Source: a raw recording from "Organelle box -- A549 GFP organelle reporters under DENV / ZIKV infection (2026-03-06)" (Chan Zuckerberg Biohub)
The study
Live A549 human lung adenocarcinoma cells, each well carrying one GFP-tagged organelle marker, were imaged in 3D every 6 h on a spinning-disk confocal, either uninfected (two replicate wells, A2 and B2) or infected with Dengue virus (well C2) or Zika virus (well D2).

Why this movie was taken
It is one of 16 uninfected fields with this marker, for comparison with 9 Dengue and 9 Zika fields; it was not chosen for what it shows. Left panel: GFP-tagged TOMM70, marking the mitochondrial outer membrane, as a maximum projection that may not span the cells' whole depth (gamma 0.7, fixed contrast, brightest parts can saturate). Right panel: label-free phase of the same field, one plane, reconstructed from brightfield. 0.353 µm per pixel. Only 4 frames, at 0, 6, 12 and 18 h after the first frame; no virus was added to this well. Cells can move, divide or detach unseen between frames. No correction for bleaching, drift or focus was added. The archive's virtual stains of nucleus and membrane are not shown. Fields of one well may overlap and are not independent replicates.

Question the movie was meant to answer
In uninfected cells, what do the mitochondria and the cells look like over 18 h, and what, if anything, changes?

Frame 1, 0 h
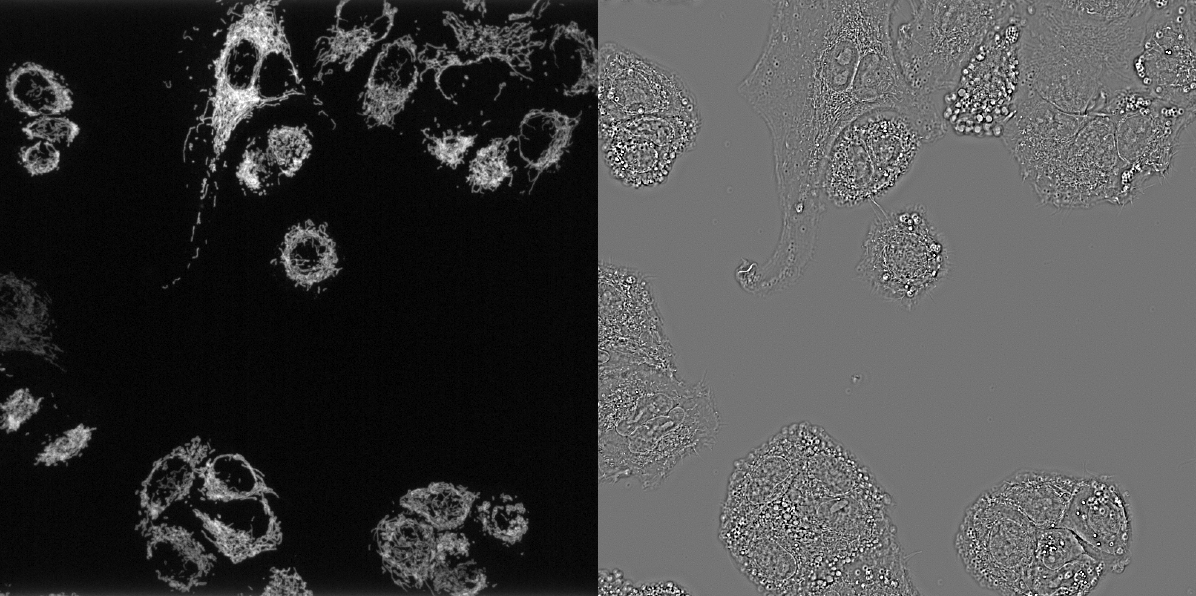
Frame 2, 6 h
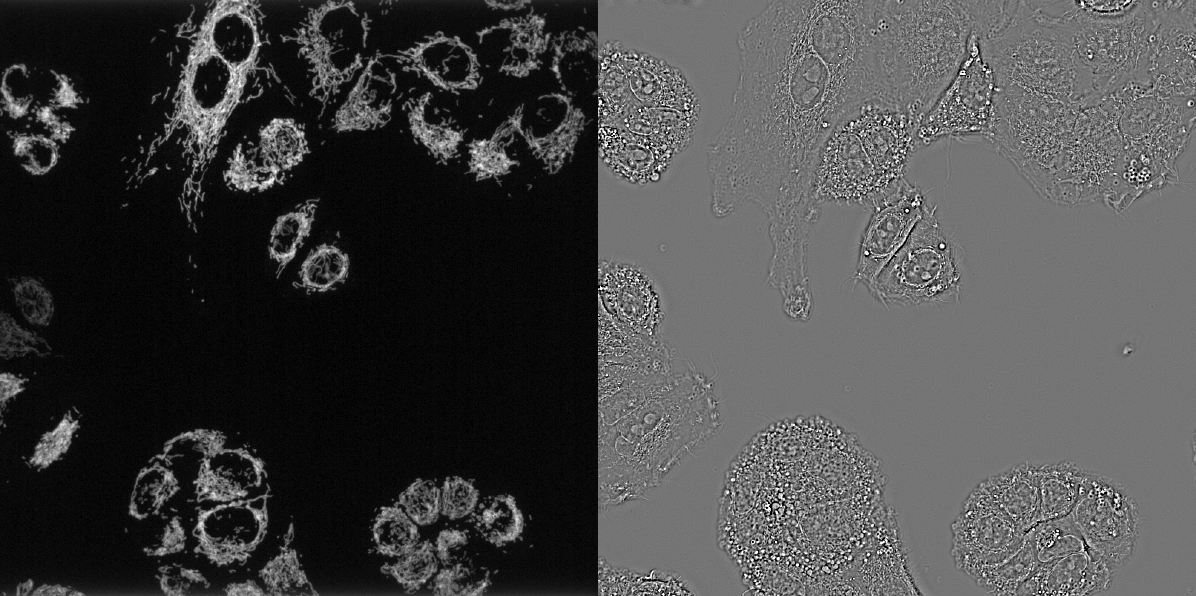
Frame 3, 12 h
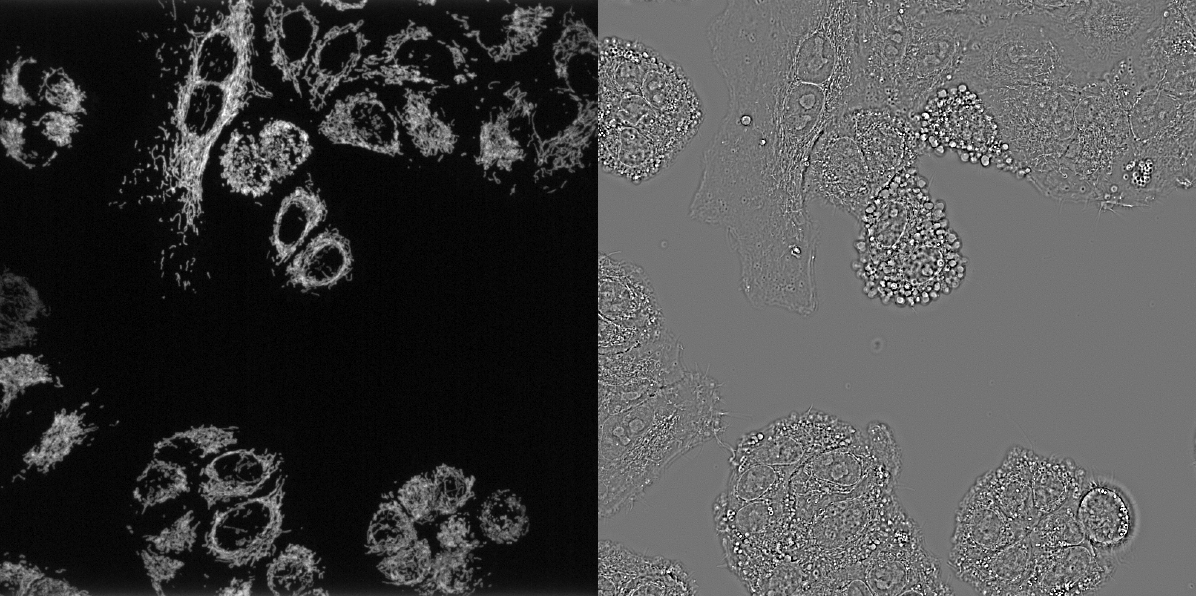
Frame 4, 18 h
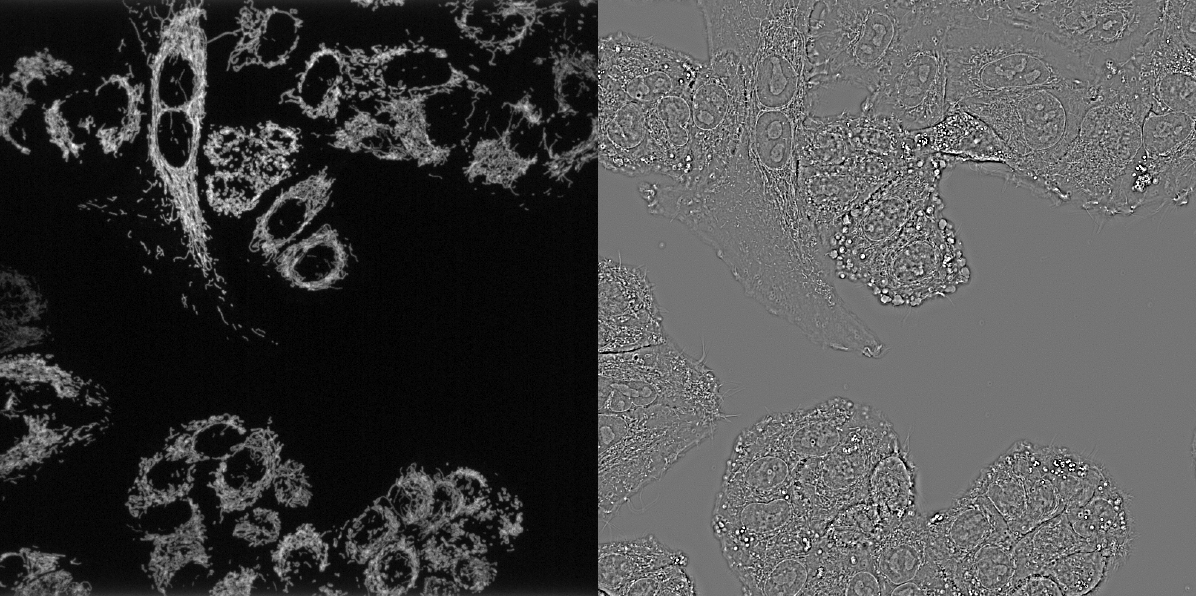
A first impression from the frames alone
Large refractile spheres come and go, and appear together in touching cells at 12 h. Seen: the angular cell is covered in large spheres at 0 h, has few at 6 h, is covered again at 12 h and is largely clear at 18 h. The presumed daughters have few at 6 h, are covered at 12 h and have fewer at 18 h. Many spheres bulge past the cell margin, and the daughters' mitochondria stay tubular throughout. Other islands do not follow the same alternation, which argues against a field-wide focus change. Inference: this could be reversible surface blebbing driven by cortical contractility and shared across a contact, or reversible vacuoles. With 6 h sampling the apparent alternation may be chance, and no rhythm can be claimed. Recurrence with survival is unusual if the blebs are apoptotic.

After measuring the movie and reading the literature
Lung cancer cells bubble, smooth, bubble again
One uninfected A549 cell was covered in bubbles 2–3 µm wide, mostly smooth 6 h later and covered again by 12 h while staying alive, but its bubbling was not shown to be linked to the neighbouring cells that bubbled at the same time.

What could not be tested comes first: no z-stack, membrane stain, fast imaging or inhibitor is available, so the nature and cause of the spheres are inferred, and no formal contact test was possible.

The spheres themselves are real. The angular cell is densely covered at 0 and 12 h and mostly clear at 6 and 18 h; the presumed daughters are flat and fibre-edged at 6 h, covered at 12 h and rimmed at 18 h. Marginal spheres are about 2–3 µm across, bulge past the outline and lack mitochondrial signal, while mitochondria stay tubular. A rough count gives 25, 11, 20, 12 for the angular cell but 7, 18, 56, 55 for the daughters, so the daughters' decline at 18 h is only a visual impression. The angular cell's texture also fails to fall at 18 h. Other islands do not alternate, and background and sharpness are steady.

Could the data processing produce this? The phase panel is one reconstructed plane, so spheres above or below it would be missed, and dark-ringed spheres in flat frames suggest some are. The margin itself changes from smooth to scalloped, which a plane shift explains poorly. The GFP projection may not span the cell, which weakens 'no mitochondria in spheres'. Nothing is averaged over time; 6 h gaps hide any turnover.

The best reading is reversible non-apoptotic membrane blebbing. Sphere-covered cells occur in all five opened movies, in uninfected, Dengue and Zika wells, so this is a common trait of these cultures. Repeated switching is less common: 3 of 13 hand-picked units with four frames, by eye, only one uninfected. Others stayed covered or clear throughout.

Sharing across a contact is not supported for the reported cells: at 12 h they are about 10 µm apart in this plane with a non-blebbing pair between them, and at 18 h they differ. Touching cells also disagree in another field of the well at 6 and 18 h. Yet sister cells often agree, so independence is not shown either. A Dengue-well pair alternates in the opposite phase, against a common clock. A tempting rule, that newly divided cells start clear and then bleb, fails: 2 of 8 dividing groups.

The record has no paper. The nearest paper I opened, PMC4773234, describes spontaneous, viable, myosin-dependent blebbing in sub-confluent mesenchymal precursors; PMC6414319 describes mitochondria-free dynamic blebs in stem cells; PMC4749172 cites bleb–lamellipodium switching. What remains is a slow on/off history in a few A549 cells: a new instance of familiar behaviour.

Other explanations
Coordination across contact: about 7% for the main pair of groups. For: both covered at 12 h; sister cells elsewhere often agree (main daughters at 6, 12, 18 h; uninfected2_1 left pair at 0–12 h; DENV lower pair at all times). Against: about 10 µm gap, a non-blebbing pair between, discordant at 18 h; touching cells disagree in uninfected2_1 at 6 h and 18 h. The needed test, a contact permutation over segmented cells, could not be run, so neither coordination nor independence is established; sister similarity may be shared history.
Focus or plane change: about 7%. For: dark-ringed spheres in flat frames look off-plane. Against: margins change shape, neighbours' nuclei stay sharp, image statistics stable.
Vacuoles, lipid or lamellar bodies: about 8% for marginal spheres; they protrude past the outline. Likely for many small internal granules.
Apoptotic blebs: about 2%; mitochondria tubular, nuclei intact, cells persist.
Wrong identity: about 5% between 6 h frames; single-nucleus cell of similar place and shape each time. The mother at 0 h is inferred.
Imaging or culture stress: not excluded.
Rhythm or common clock: not supported; DENV lower pair runs few/covered/few/covered, opposite in phase.
Post-division rule: rejected. Covered 6 h after a clear, newly divided stage in only 2 of 8 dividing groups (main daughters, uninfected2_1 quartet); five were not densely covered later and one was already sphere-bearing at 6 h.

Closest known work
Nearest, PMC4773234 (opened, passages): spontaneous, non-apoptotic dynamic blebs in viable sub-confluent mouse mesenchymal precursors, all over rounded cells and then at leading edges as they elongate; reduced by blebbistatin. Same: viable cells, blebbed when rounded, less so when spread. Differs: cell type, follows seeding, fast imaging; left as new here is a covered/clear/covered/clear history over 18 h in an A549 cell.
PMC6414319 (opened, passages): dynamic versus apoptotic blebs in freshly plated human embryonic stem cells; mitochondria in cell bodies, not blebs; attachment ends blebbing. Differs: just plated, usually under an hour.
PMC4749172 (opened, passages): blebbing and lamellipodial Walker sublines; cites rapid bleb–lamellipodium transitions. Differs: selected rat sublines.
PMC5363831 (opened, passages): bleb-forming colon cancer cells; no on/off history.
PMC10329692 (abstract only): neuronal cells recover from blebbing after ethanol.
PMC13613449 (abstract only): harvested A549 blebs used for membranes.

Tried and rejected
Detectors in checks recovered about ten of dozens of visible spheres and failed their positive control; a check counted mitochondria. Whole-field totals from a check are dominated by granules and are not used to compare conditions. The idea that newly divided cells start clear and then bleb was tested and failed (2 of 8 groups). A contact permutation test was not possible without cell segmentation. Unit states in checks were scored by eye, unblinded, on hand-picked traceable cells. Literature searches gave no A549 time-course match.

